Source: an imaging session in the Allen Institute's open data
# A motor cortex neuron that often fired as movements ended, put in charge of the water

For fifteen minutes, one neuron in the motor cortex of a mouse controlled a water spout. Many of its neighbours became active when the animal began to move, judging by small shifts of the brain, but this one tended to burst as a movement ended. It often fired again after the water was won, which held up the next trial. The mouse succeeded on 73 of 96 trials, yet the neuron never became more active, and the firing it produced before the task would have won nearly as large a share of trials.

Separately, of 51 cells followed while targeted flashes of light probed the circuit, eight jumped to a high calcium level and stayed there for anything from half a minute to nearly an hour.

## The circuit and the experiment

The cells lay 140 micrometres deep in primary motor cortex, in upper layer 2/3. This layer combines sensory and frontal input and passes it to the deeper neurons that command movement. The mouse was an eight-month-old female, held by the head under a two-photon microscope. A virus had supplied her neurons with the calcium indicator jGCaMP8s, which brightens when a cell fires. She was also bred to make a second indicator and the light-gated channel ChRmine in glutamatergic cells of the Vglut2 lineage. The virus does not select for that lineage, so the 750 cells followed during the task are probably a mixture, mostly excitatory. Fewer than half gave clear calcium transients.

Each trial began with a tone and the spout out of reach. The brighter one chosen cell became, the faster the spout stepped toward the mouth. This cell is called the conditioned neuron. Arrival within ten seconds was a hit, and a lick then released water. After a hit, the next trial waited until the neuron fell quiet, and began two seconds later. Before and after the task, a second laser delivered a 19-minute run of about a thousand brief, targeted flashes.

In published work with this task, the conditioned neuron is chosen for being very active but weakly tuned to the start of a trial. Mice typically raise its activity within minutes while most other cells change little (Daie and colleagues, bioRxiv preprint, 2026). This mouse seemed to know the routine, since she licked a median of 0.08 seconds after the spout arrived. How many sessions she had already done is unknown.

Apart from licks, body movement was not measured directly. Its stand-in here is a slight shift of the brain under the microscope, of the kind that licking and locomotion are known to cause (Ryan and colleagues, Journal of Physiology, 2020). A typical shift spanned about a sixth of a cell's width and lasted about half a second. "Movement" below means such a shift, and the body part responsible is unknown.

## The conditioned neuron

### It tended to burst as movements ended

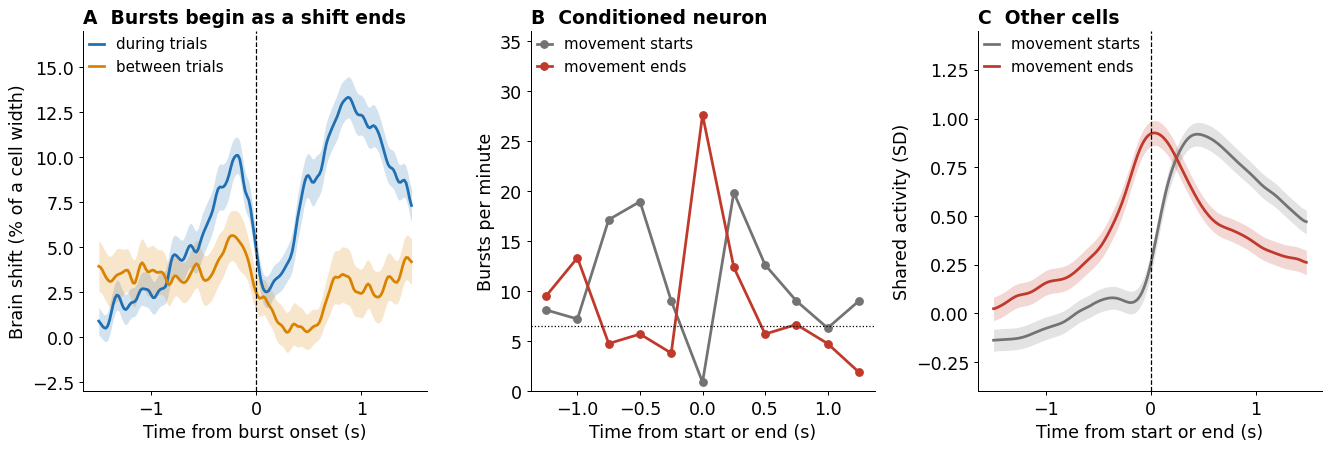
The conditioned neuron fired 98 large bursts, with a median peak 240% above its resting brightness. On average the brain shift peaked 0.2 seconds before a burst and was falling fastest just as the burst began. This was clear during trials and weaker between them (panel A; the later blue peak falls about when the mouse reached for the water).

A burst began within a quarter of a second of 41 of 252 movement ends, or 16%. The same was true of only 9 of 266 movement starts, or 3%, where chance would give 5% (panel B; the dotted line is the average burst rate). Bursts were also common shortly before starts, mostly when they brought the spout in, and shortly after them, as brief movements ended. Among 116 bright, frequently bursting cells, none had bursts more strongly tied to the return of the brain to rest, although a few came close.

Still, most bursts came at other times, and not every kind of ending worked. Away from rewards 18% of movement ends brought a burst, but in the first 1.5 seconds of drinking only about 7% did. The last lick of a drinking bout brought one on 5 of 73 occasions, no more than chance.

The surrounding population was tied more to beginnings. Its strongest shared pattern of activity, called shared activity below, rose at movement starts and fell after movement ends (panel C). This pattern carried only 4% of all the variation in the cells' signals, but it tracked the brain shift with a correlation of 0.60. About 27% of cells clearly followed it, and only 2% clearly opposed it.

A cell sliding into focus could mimic a burst, but that fits poorly here. Most movement ends brought no burst, and the neuron's brightness more than tripled when one came. Two cells whose calcium was stuck at a high level changed by less than 1% on average at the same moments.

One plausible mechanism is release from inhibition. In whisker motor cortex, about half of layer 2/3 neurons reduce their firing when whisking starts ("Movement initiation signals in mouse whisker motor cortex", Neuron, 2016). A cell that is both excited and inhibited during a movement would fire if the inhibition lifted first. That is a guess. The cell might instead sense a limb returning to rest. A delayed response to starts fits less well, since its signal rose at the ends of short and long movements alike.

### It won water without becoming more active

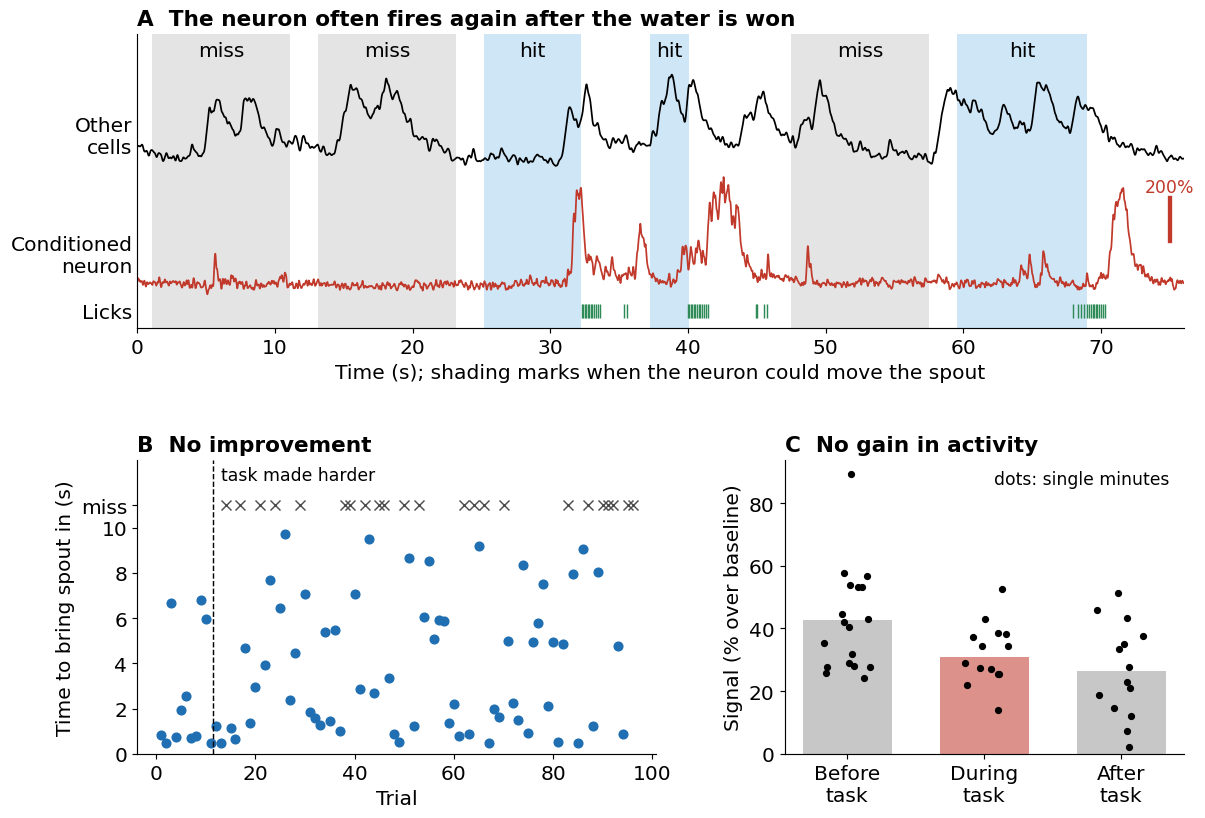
The first 11 trials were all hits, with a median time of 0.8 seconds. The experimenter then nearly doubled the rise in brightness needed for full spout speed, and eased the rule slightly around trial 42. The three stretches after trial 11 gave 22 hits in 29 trials, 20 in 28 and 20 in 28, with no trend toward faster success (panel B). The neuron's mean signal fell by about 40% from the first 11 trials to the last 28, while the typical active cell held steady.

Nor did the task lift the cell above its earlier level. Leaving aside its direct responses to flashes, it averaged 43% above baseline in the flash run before the task, 31% during the task and 27% in the run afterwards (panel C). When its earlier activity is replayed through the harder rules, it wins 74% of trials, although no reward depended on it at the time. Its activity during the task, replayed the same way, wins 81%. Two minutes of rest just before the task, enough for about ten trials, do about as well. The replay is a little generous, since the mouse really won 73% of the harder trials.

One result points the other way. Before the task the neuron's activity came in longer clumps, and during the task it was spread more evenly. That pattern paid somewhat better: the mouse earned 4.6 rewards a minute on the harder trials, against 3.9 for the replayed earlier activity. She may have shaped the timing of the cell's firing, or the rhythm of trials and drinking may have done so for her.

There may have been little pressure for growth, since the cell's existing habits already supplied water about four times a minute. Thirst also seems to have waned, as licks per reward fell from about 13 to about 9.

### Much of its firing came too late to help

After 49 of the 73 rewards the neuron was strongly active again before the next trial, and after 24 it exceeded the peak that had won the water (panel A above). Between 1.5 and 3 seconds after reward, it stood further above its own average than all but six of the 750 cells. In all, 69% of its signal fell in the 45% of the session when it could not move the spout.

This had a cost, because each new trial waited for the neuron to fall quiet. The wait exceeded a second after 26 hits and added up to 91 seconds, a tenth of the session. There was also a benefit. On 24 trials the neuron was already active in the second before the tone, and these took a median of 1.2 seconds. The others took 6.1 seconds, counting misses as the slowest. Many fast successes were therefore under way before the trial began.

It is tempting to call the late firing a reward response, but it does not need one. A trial ends as soon as the cell has fired enough, so the rest of any cluster of bursts falls outside the trial. Replayed activity from before the task puts even more of the signal there, 84%. The simplest account is a cell that fires in clusters lasting seconds.

### Like most cells here, it had few close partners

Only three of the other 749 cells had a correlation above 0.2 with the conditioned neuron; the typical cell had two such partners. The best partner, at 0.32, lay about six cell widths away, too far for light from one to be mistaken for the other. The task did not build this partnership: the two were more strongly correlated before it, at 0.46.

The surrounding cells together predicted 18% of the variation in the neuron's signal in held-out stretches of the recording, an ordinary figure for a bright cell here. In the half second before a burst, they distinguished that moment from a quiet one with 70% accuracy, where chance is 50%. They gave only a weak sign of which movement ends would bring a burst, scoring about 58%.

Misses show the same loose link. In 16 of the 23 misses the population surged at least once, and a typical miss contained three movements. The mouse moved, the network responded, and the one cell that mattered did too little. Movement seems to supply one occasion for a burst, while something largely unseen decides whether it happens. That could be input from outside the imaged plane, or a detail of posture that the brain shift does not capture.

## The surrounding cells

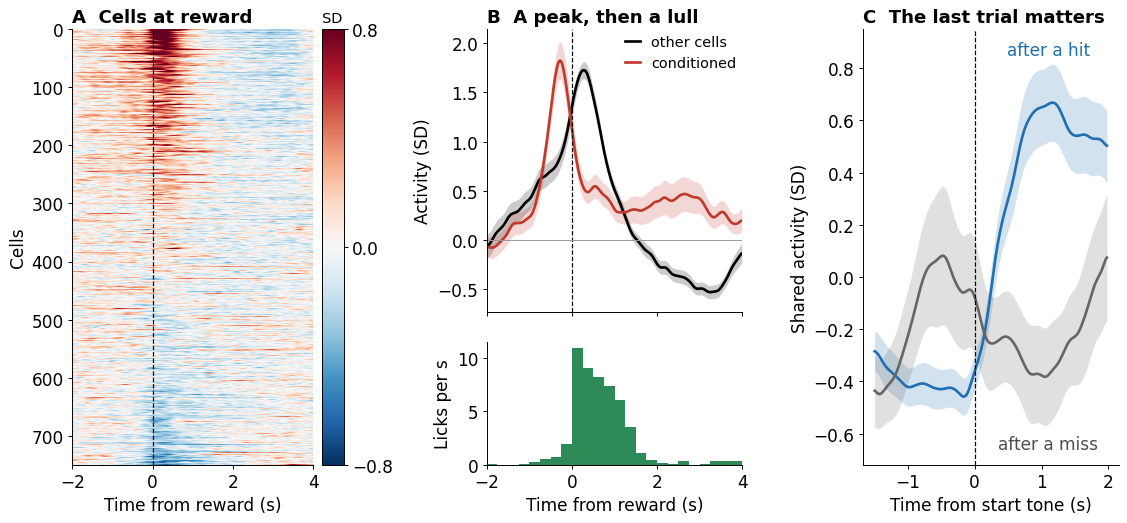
### They marked the start of drinking, then went quiet

The conditioned neuron peaked about 0.3 seconds before reward, as the rules require. Shared activity peaked about 0.3 seconds after it. In the first 0.6 seconds of drinking, 259 cells (35%) were brighter than usual and 138 (18%) were dimmer, where chance would put about four in each group. Panel A orders the cells by one half of the rewards and shows their responses to the other half. Colours and curves are in standard deviations (SD) of each signal.

The rise reflects real firing, since sharp calcium transients became twice as frequent around reward. The dimming is less secure. The typical dimmed cell lost 6% of its brightness, and the two cells with stuck calcium lost 5% and 12% at the same moment, probably by slipping out of focus.

The peak was brief. Shared activity had halved by 0.8 seconds, while the tongue was still licking about eight times a second (panel B). A lull followed: between 1.5 and 3 seconds after reward, 161 cells were below their usual level and only 34 were above it.

On held-out trials, the whole population told the start of drinking from other moments in a trial with 93% accuracy. One random cell gave 55%, ten gave 73% and fifty gave 84%. The two most informative cells gave 83%, but the brain shift alone gave 86%.

These cells probably signal the action of going for the spout more than the water itself. They began to rise before water was delivered, and the brain shift peaked at about the same time. Discounting what the sideways shift could explain left 141 cells raised and 80 lowered. The shift also subsided while licking went on, so the cells may follow a brief movement of the body rather than the rhythm of the tongue.

### They answered the start of a trial only after a hit

The same tone opened every trial, but the response depended on the trial before (panel C). After a hit, shared activity rose by 0.58 standard deviations within 0.7 seconds, and 108 cells responded. After a miss it fell by 0.25, and one cell responded. There were fewer misses, but equally small samples of trials after hits still gave 20 to 56 responding cells. The conditioned neuron showed no reliable response to the tone, as expected from the way such cells are chosen.

Part of the difference lay in the starting point, since the population was quieter after drinking. Among trials that began from a quiet state, however, the rise was still 0.64 after hits and 0.05 after misses. The difference also held in slow trials, so an early next reward does not explain it.

This need not be a memory of success. After a hit the spout withdraws all the way from the mouth as the trial starts, whereas after a miss it has usually come less than halfway in. The brain shift showed the same dependence on the last trial, and when the brain stayed still the rise after hits was only 0.2. The likeliest reading is that the cells respond to the departing spout and the mouse's reaction to it, and hardly at all to the tone. Greater alertness after water could also contribute.

In the second before the tone, the population revealed the previous outcome with 73% accuracy, probably through the lull after drinking. It predicted the coming hit or miss at 48%, no better than chance, and gave only a weak hint of whether the trial would be fast (61%). The mouse won 75% of trials after hits and 77% after misses, so the large response at the start came with no gain in success.

## Eight cells whose calcium stayed high

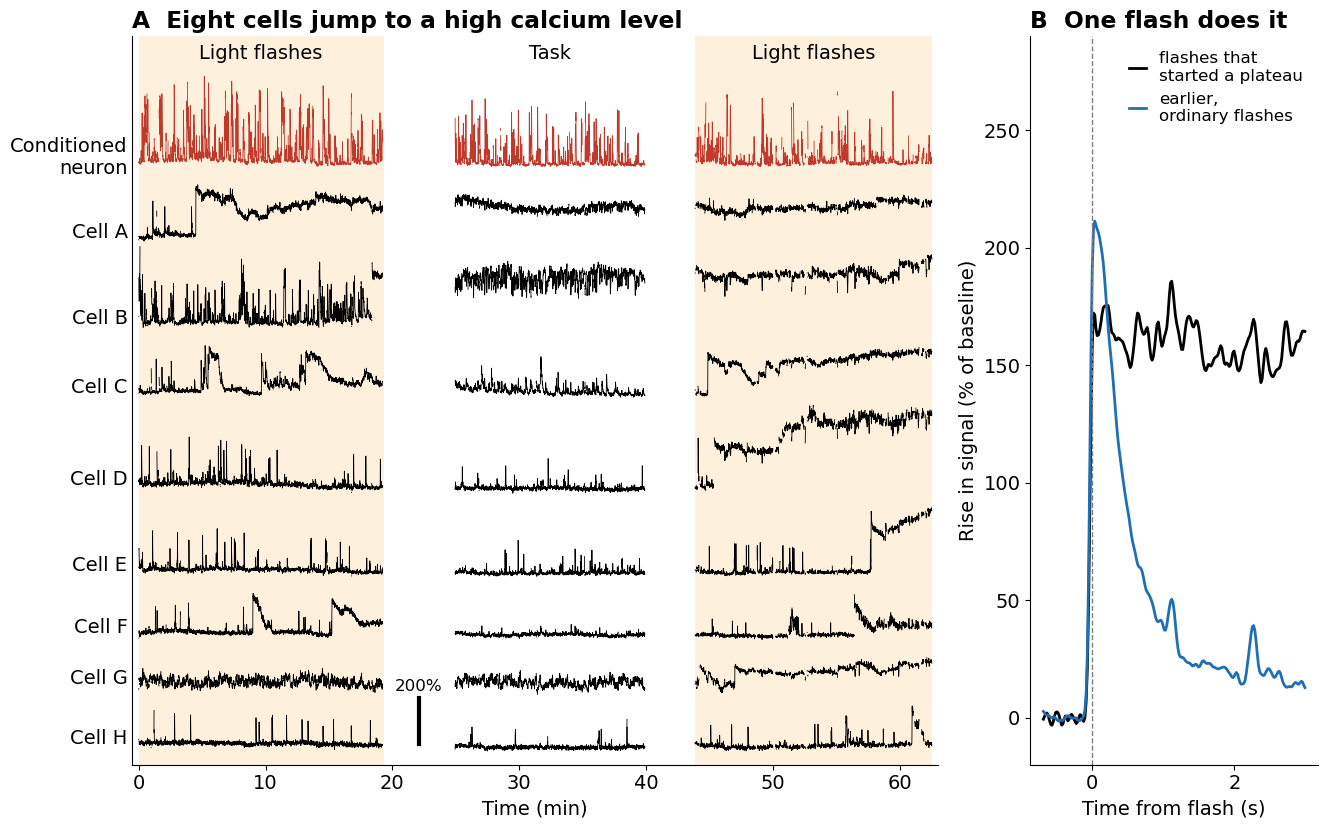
During the flashes only 51 selected cells were followed, including the conditioned neuron. A flash typically drove one of them, raising its brightness by about 170%. Large effects on the others were almost absent. Of 1,628 ordered pairs of cells, only one showed a follower response above 20% in both runs, and those two cells were close enough for stray light to explain it. Weak connections would not have been detected.

Eight cells, or 16%, behaved very differently. An ordinary response to a flash halved in about 0.4 seconds. Then, on one flash, calcium rose and did not fall (panel B). There were 13 such plateaus lasting half a minute or more. Ten began at a flash, and three began in brief gaps in the record. None began during the task, when only the imaging laser was on.

Four cells recovered from plateaus lasting up to about two minutes, and three of them later entered another. Six of the eight were still high when the recording ended, at 2 to 3.9 times their original brightness, while the typical unaffected cell ended at 0.95 times. The earliest, cell A in the figure, was high in every recording over the next 58 minutes. Cells A and B went through the whole task in this state, without their former sharp transients.

A change of focus cannot easily explain this, because each cell jumped at its own moment while the rest carried on. The most likely cause is injury. A focused pulsed laser may breach the membrane and let calcium in faster than the cell can remove it, with recovery if the membrane reseals. A lasting depolarisation triggered through ChRmine is another possibility. The eight were about 37% brighter than the rest to begin with, which hints that heavy expression of the introduced proteins makes a cell vulnerable. Neither mechanism was tested.

The conditioned neuron never entered a plateau. Its direct response to light did fall by 45% between the two runs, the second largest drop among 40 comparable cells. But the typical cell's response also fell, by about a quarter, so the change cannot simply be credited to learning.

## What the session suggests

This is one neuron in one mouse on one day, and it does not overturn the finding that mice usually learn this task. It shows that a high success rate can come largely from firing that a cell already had. Here the strongest pattern in the local population rose as movements began, while the conditioned neuron favoured their endings. If a mouse first tackles the task by trying movements, then a cell's place in the course of a movement may help decide how quickly it can be brought under control. Comparing cells that fire at starts with cells that fire at ends, across many sessions, would test that idea.

